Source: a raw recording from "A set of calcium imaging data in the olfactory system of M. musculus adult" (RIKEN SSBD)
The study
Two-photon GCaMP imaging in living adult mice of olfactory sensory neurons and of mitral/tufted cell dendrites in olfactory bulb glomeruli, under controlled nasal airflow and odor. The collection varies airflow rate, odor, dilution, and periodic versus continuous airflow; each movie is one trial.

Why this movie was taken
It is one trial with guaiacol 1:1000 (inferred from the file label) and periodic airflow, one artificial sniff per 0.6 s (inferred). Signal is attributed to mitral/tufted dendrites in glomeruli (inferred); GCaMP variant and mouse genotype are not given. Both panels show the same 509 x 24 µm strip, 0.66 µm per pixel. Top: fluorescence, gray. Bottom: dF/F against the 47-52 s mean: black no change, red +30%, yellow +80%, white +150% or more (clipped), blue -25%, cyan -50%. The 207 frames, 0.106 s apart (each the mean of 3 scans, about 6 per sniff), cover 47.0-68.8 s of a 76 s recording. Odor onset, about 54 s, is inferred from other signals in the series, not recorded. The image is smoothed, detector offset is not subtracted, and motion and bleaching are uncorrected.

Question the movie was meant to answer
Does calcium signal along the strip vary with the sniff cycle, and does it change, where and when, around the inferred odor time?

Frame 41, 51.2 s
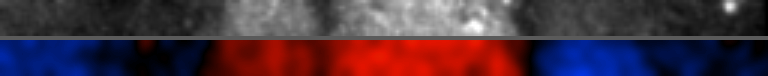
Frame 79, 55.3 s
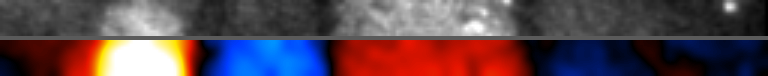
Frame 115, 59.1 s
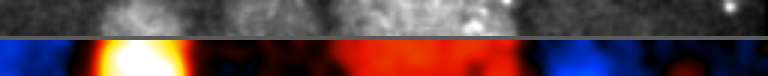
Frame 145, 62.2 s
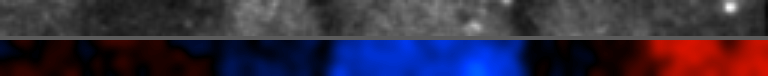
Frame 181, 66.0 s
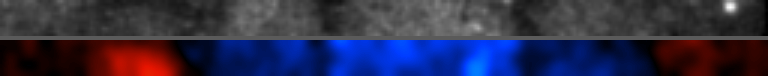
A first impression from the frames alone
Suppression removes mainly the peaks and ends in one sniff while the neighbour is still strongly driven. Seen: during odor the smaller glomerulus stays well below its mean at most sampled phases and reaches only about its mean at 59.1 s. By 61.3 s it is near its mean while the responsive glomerulus is still high, and it is above its mean at 61.9 s. The notes place full recovery at the 60.8 s sniff, when the responsive glomerulus still peaks at about two thirds of its odor level. Inference: inhibition proportional to the responsive neighbour should lift gradually. Guaiacol could instead reduce this channel's airflow-evoked receptor input, for example by receptor antagonism or a presynaptic block, with a higher concentration threshold than the neighbour's excitation. Interneurons driven from outside the strip could do the same.

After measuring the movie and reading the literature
Odor silencing ends before the neighbour's excitation
In both of two trials of one strip of mouse olfactory bulb, a smell made one patch answer each puff of air about a quarter less strongly, and this loss vanished within a single puff as the smell cleared, although a strongly activated patch beside it still responded at about 60% of full strength; the cause is untested.

The cause of this suppression is untested: axon imaging, a dilution series, local GABA block and odor measurement were all unavailable, and one glomerulus in two trials of one field was counted.

Mitral/tufted glomeruli on this strip pulse with every artificial sniff. Guaiacol makes one nearly silent glomerulus respond strongly, adds to the bright one, and weakens the smaller glomerulus between them. The first reader claimed that the weakening removes mainly the peaks and ends in one sniff while the excited neighbour is still driven.

The second half holds. All 20 odor sniffs across two trials are suppressed, and in 4 of 4 post-odor sniffs where the neighbour keeps more than a quarter of its response, the small glomerulus already exceeds every pre-odor sniff. At the first of these the neighbour stands at 62% and 60%. Suppression proportional to the neighbour misses that sniff by 11.8 and 7.6 standard deviations, and by 6.9 and 4.0 even with a fitted rebound.

The first half does not hold as a proportion. Peaks fall to 0.75 and 0.76 of baseline, troughs to 0.72 and 0.75, with phase unchanged. The glomerulus is turned down as a whole.

The bright glomerulus loses its odor excitation in the same sniff, which suggests a shared odor threshold. Yet three measurements restrain the reader's inference. Thresholded or sigmoid inhibition from the responsive neighbour, plus rebound, fits almost as well as a plain odor-on step. Inhibition from the bright glomerulus alone fits worst. Sniff-by-sniff coupling within odor supports neither neighbour. Other glomeruli are inconsistent: the far-left one recovers a sniff later, and the right-hand one stays reduced clearly only in movie 72. What is ruled out is a linear copy of the neighbour, not the neighbour as a source. Direct loss of airflow input remains possible but nothing here is specific to it.

Averaging of three scans, smoothing and excerpting blur timing to about 0.1 s but cannot move a change by whole 0.6 s sniffs (inference). Display contrast is fixed, and ten sub-blocks switch together. Indicator saturation could make the neighbour look more strongly driven than the odor level warrants; it cannot create the small glomerulus's recovery.

In print, suppressed mitral/tufted calcium usually accompanies reduced glutamate (PMC8059884), survives GABA-B block (PMC8578712) and depends sigmoidally on population excitation (PMC11908152). Only the one-sniff dissociation during clearance was not found there; the probable source, Iwata 2017, could not be opened.

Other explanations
1. Linear inhibition from the responsive neighbour. For: adjacent, onset in the same sniff. Against: 11.8 and 7.6 SD misses; with rebound 6.9 and 4.0 SD. About 3%.

2. Thresholded or sigmoid inhibition from that neighbour plus rebound. For: fits at rms z 0.76-1.13, recovery-sniff misses only 0.7-2.1 SD; overshoot is real; sigmoidal excitation-suppression relations are published. Against: needs a threshold near half or more of the neighbour's odor response, set by very few sniffs. About 33%. This replaces my earlier hand estimate of a 3-5 SD shortfall, which the fit contradicted.

3. Inhibition from other glomeruli. For: bright dropout in the same sniff; opposite slow drifts during odor. Against: inhibition driven by the bright glomerulus alone, with rebound, fits worst of all (rms z 2.20 and 1.62), and detrended sniff-by-sniff correlation with it is +0.23 (n=20). So an off-strip source is likelier than the bright one. About 33%.

4. Guaiacol lowers this channel's airflow-driven input. For: scaling with unchanged phase; suppressed mitral/tufted calcium usually accompanies reduced glutamate. Against: output inhibition could scale alike; a GABA-B presynaptic block is made less likely by; nothing here is specific to it. About 28%.

5. Motion, focus, bleaching or display. Against: uniform sub-blocks, one-sniff switch, repeat. About 3%.

Onset lag does not discriminate, since odor arrives in the small glomerulus's trough.

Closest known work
NEAREST: PMC8059884 (passages read): glutamate and calcium imaged in the same mitral/tufted glomeruli; suppressed calcium was nearly always accompanied by suppressed glutamate, and receptor-level inhibition is listed among causes. Same: odor-evoked glomerular suppression and the input-reduction idea. Left as new: only the within-one-sniff dissociation from a still-driven neighbour during odor clearance, in one field.

PMC11908152 (passages read): suppression scales sigmoidally with population excitation; also notes that Economo et al. 2016 found excitation poorly predictive of suppression strength. Differs: steady concentrations, awake, not sniff-resolved clearance. Its sigmoid could by itself account for the present dissociation.

PMC8578712 (passages read): suppression persists under GABA-B block. Differs: no offset dissociation in the passages read.

PMC7335155 (passages read): antagonism and inhibitory responses in receptor neurons. Differs: mixtures, not airflow drive.

PMC6367436 (passages read): strong lateral inhibition comes from few, unorganised glomeruli.

PMC13116878 (passages read): basal glomerular activity partly airflow-driven; odor-inhibited glomeruli.

PMC6597857 (passages read): inhalation-linked suppression with GCaMP6f.

PMC3610170 (passages read): odor-offset effects tied to sniff bursts.

Economo 2016, Inagaki 2020 and Iwata 2017 were not available in the searches.

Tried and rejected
- 'Mainly the peaks': peaks and troughs scale alike.
- Linear tracking of the responsive glomerulus, with and without rebound: rejected.
- Inhibition from the bright glomerulus alone: worst fit.
- My claim that thresholded neighbour inhibition falls short by 3-5 SD: withdrawn after fitting.
- My claim that the right-hand glomerulus's suppression outlasts the switch: kept for movie 72 only.
- Edge motion or bleed-through: against, by ten sub-blocks.
- Onset latency: uninformative.
- Detrended coupling to bright or responsive glomerulus: r=0.23 and 0.25, n=20, no support for either.
- One script failed on a syntax error and was rerun.

